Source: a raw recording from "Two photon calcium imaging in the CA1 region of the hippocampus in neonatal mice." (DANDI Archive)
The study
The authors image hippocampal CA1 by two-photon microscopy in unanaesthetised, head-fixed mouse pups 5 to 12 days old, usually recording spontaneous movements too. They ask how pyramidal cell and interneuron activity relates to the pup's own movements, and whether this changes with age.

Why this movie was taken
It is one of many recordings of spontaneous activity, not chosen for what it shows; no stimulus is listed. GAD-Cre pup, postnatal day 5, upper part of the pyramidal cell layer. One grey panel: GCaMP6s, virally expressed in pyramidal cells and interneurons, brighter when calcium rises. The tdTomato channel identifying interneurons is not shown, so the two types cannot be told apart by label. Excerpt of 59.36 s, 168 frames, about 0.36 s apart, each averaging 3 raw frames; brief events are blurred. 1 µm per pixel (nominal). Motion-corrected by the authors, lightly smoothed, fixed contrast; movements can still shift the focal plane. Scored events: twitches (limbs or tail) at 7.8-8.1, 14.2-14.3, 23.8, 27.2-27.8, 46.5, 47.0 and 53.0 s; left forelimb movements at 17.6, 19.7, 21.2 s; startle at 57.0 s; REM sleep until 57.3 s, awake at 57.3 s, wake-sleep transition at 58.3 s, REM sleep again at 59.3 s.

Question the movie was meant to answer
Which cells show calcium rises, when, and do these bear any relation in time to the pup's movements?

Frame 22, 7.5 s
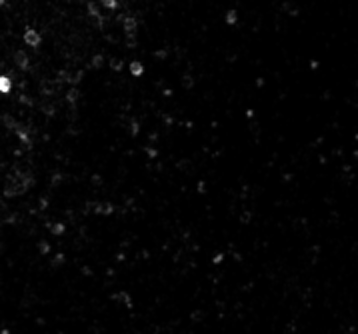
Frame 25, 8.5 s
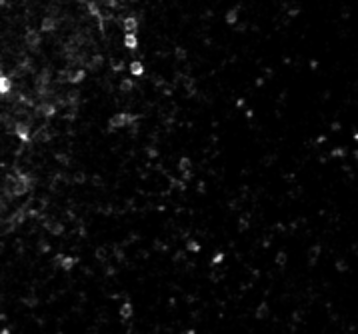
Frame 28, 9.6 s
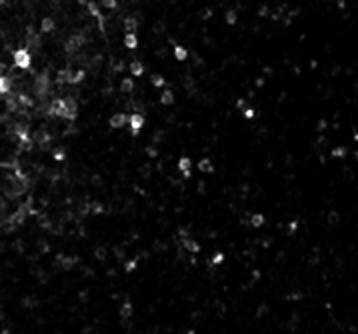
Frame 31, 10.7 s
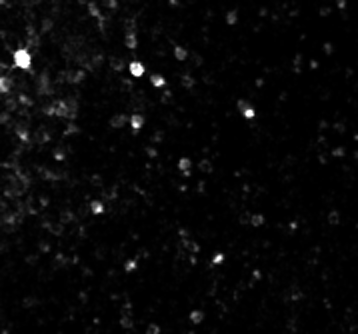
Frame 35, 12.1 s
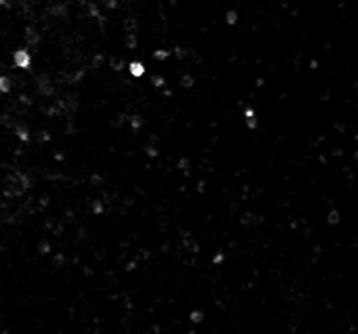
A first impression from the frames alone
A star-shaped cell lights up before broad activity builds, not with its peak. Seen: a small profile with several thin radiating processes flashes at 4.3-5.0 s, ahead of the loose coincidence near 6 s. It lights again at 43.4-44.1 s in a nearly silent layer, about a second before the buildup that starts at 44.4 s, and re-brightens at 45.1-45.9 s. It then dims as the network peaks at 46.9 s, and it is inconspicuous in the other broad events. Established: in developing hippocampal slices some widely branching GABAergic 'hub' neurons can lead or trigger synchronous events. Inference: this could be such a leader cell. It could instead be a dendritic tuft above its soma, or an astrocyte if the promoter is leaky, since there is no clear dark nucleus.

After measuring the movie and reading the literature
A branching cell sometimes fires before group bursts
In one minute of recording from a 5-day-old mouse pup's hippocampus, one branched cell lit up one to two seconds before 2 of 7 bursts of group activity, but it also fired during bursts, and chance can explain the timing.

First, what cannot be tested: the red interneuron channel, depth stack, stimulation and the other 96% of the session are absent. The lead tests that could be run do not exceed chance clearly.

Early in life CA1 alternates between near silence and bursts. In slices, some widely branching early-born GABA cells anticipate and influence bursts. Does the star-shaped cell do so in a living pup?

The cell is real. A hub with at least five thin arms lights at 4.24 and 42.75 s with virtually the same image (r = 0.97), a rise within 1-2 frames, decay of about 0.9 s, and no frame shift. Fast kinetics and the synapsin promoter make a neuron likely (inference). Its class is untested.

Its onsets precede 2 of 7 bursts by 1-2 s, and only 1 of 4-6 if small bursts are left out. After 42.75 s recruitment grows, with four onsets at 44.2 s and 26 at 44.9-45.2 s, and the star fades by the peak. At 4.24 s another bright cell rises with it.

The first reader overstated the rest. The cell fires at 8.1 and 9.2 s, inside a large burst. It does not lead the other five bursts. The stretch before 42.75 s was not silent: single cells fired at 38.5, 39.6-39.9 and 40.6 s, with no burst within 2.5 s, and another profile rose at 43.5 s before the burst. I had first counted about 4 s without activity; that was wrong.

Chance: two isolated onsets would both precede bursts about 8% of the time; circular shifts give p = 0.07-0.11, before allowing for the choice of this cell after looking. Other cells' isolated onsets preceded bursts in 3 of 7 cases. In the star's favour, only 2 of 266 other cells precede as many bursts at the lower thresholds. In five other movies, 1 of 15 multipolar cells picked by eye preceded two bursts, and 6 of 35 onsets did.

Averaging of 0.36 s cannot make a 1.4-2.1 s order, but the short excerpt and single plane can mislead: earlier cells may lie out of plane.

The source paper says that about 55% of transients at P5-6 fall in synchronous events, so a cell firing both inside and outside them is ordinary. The nearest paper, PMC7486410, states the hub idea for slices. What is left as new is one cell's order before 2 of 7 bursts, not above chance. A leader role is neither shown nor excluded; the full recording with the red channel would decide.

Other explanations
(1) A leading or hub GABA neuron: about 7%. For: the order in 2 of 7 bursts. Against: the other 5 bursts, no red channel, no causal test; the 1-2 s lead is long for direct synaptic triggering (inference).
(2) An early responder to a shared slow input, not a leader: about 10%. For: gradual recruitment from 42.75 to 46 s, before the next scored twitch at 46.5 s. Against: nothing decisive; untested.
(3) Astrocyte: about 2%. Against: hSyn promoter, 1-2 frame rise, about 0.9 s decay.
(4) Artefact such as a focal shift: about 1%. Against: no frame shift, same image twice.
Interneuron versus pyramidal cell with basal dendrites in plane cannot be settled. A nearby cell at (32,38) has radiating processes and a clear dark nucleus.

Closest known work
Nearest: PMC7486410 (passages opened). It states that CA3 hub cells anticipate and coordinate bursts in postnatal slices; stimulating 3 of 6 early-born CA1 GABA cells changed burst frequency (2 down, 1 up) against 0 of 8 controls. Same: region and the idea. Differs: neonatal slices with identified, stimulated cells; in vivo data from adults. Left as new here: only that one unidentified cell in a living P5 pup preceded 2 of 7 bursts, not above chance.
PMC4949683 (passages opened): early-born hub GABA neurons branch heavily by P3; all those recorded at P5-7 in CA3 slices took part in giant depolarising potentials.
PMC9762703 (passages opened): in vivo CA1 network bursts from P4, explained by network instability; no single leader cell in passages read.
PMC11501041 (abstract only): single CA1 interneurons probed optically in mice in vivo.

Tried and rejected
Tests that could not be run: red channel, z-stack, stimulation, and the remaining raw frames of this session.
Projection, averaging, excerpting: each frame averages 3 raw frames (0.36 s), which cannot create a 1.4-2.1 s order but hides order within one frame, as at 4.24 s. No projection was used for timing. A single optical plane can hide the soma, so the star shape may be a slice through proximal dendrites. The excerpt is 504 of 12,500 raw frames (4%), and two events in it can be a chance sample; cells outside the plane may have fired first.
Rejected: plane or registration jump; astrocyte, made unlikely by kinetics and promoter. Negative template coefficients at 21-31 s come from background and neighbours. Template match falls at 8-10 s because of the crescent neighbour, so arms and blobs were measured separately; the arm points also rise with background at 21-30 s, so the blobs are the better evidence. My onset detector missed weaker single-cell events in the quiet stretch, corrected in a check. Kinetics first failed on a missing array, redone. Searches gave no direct match.

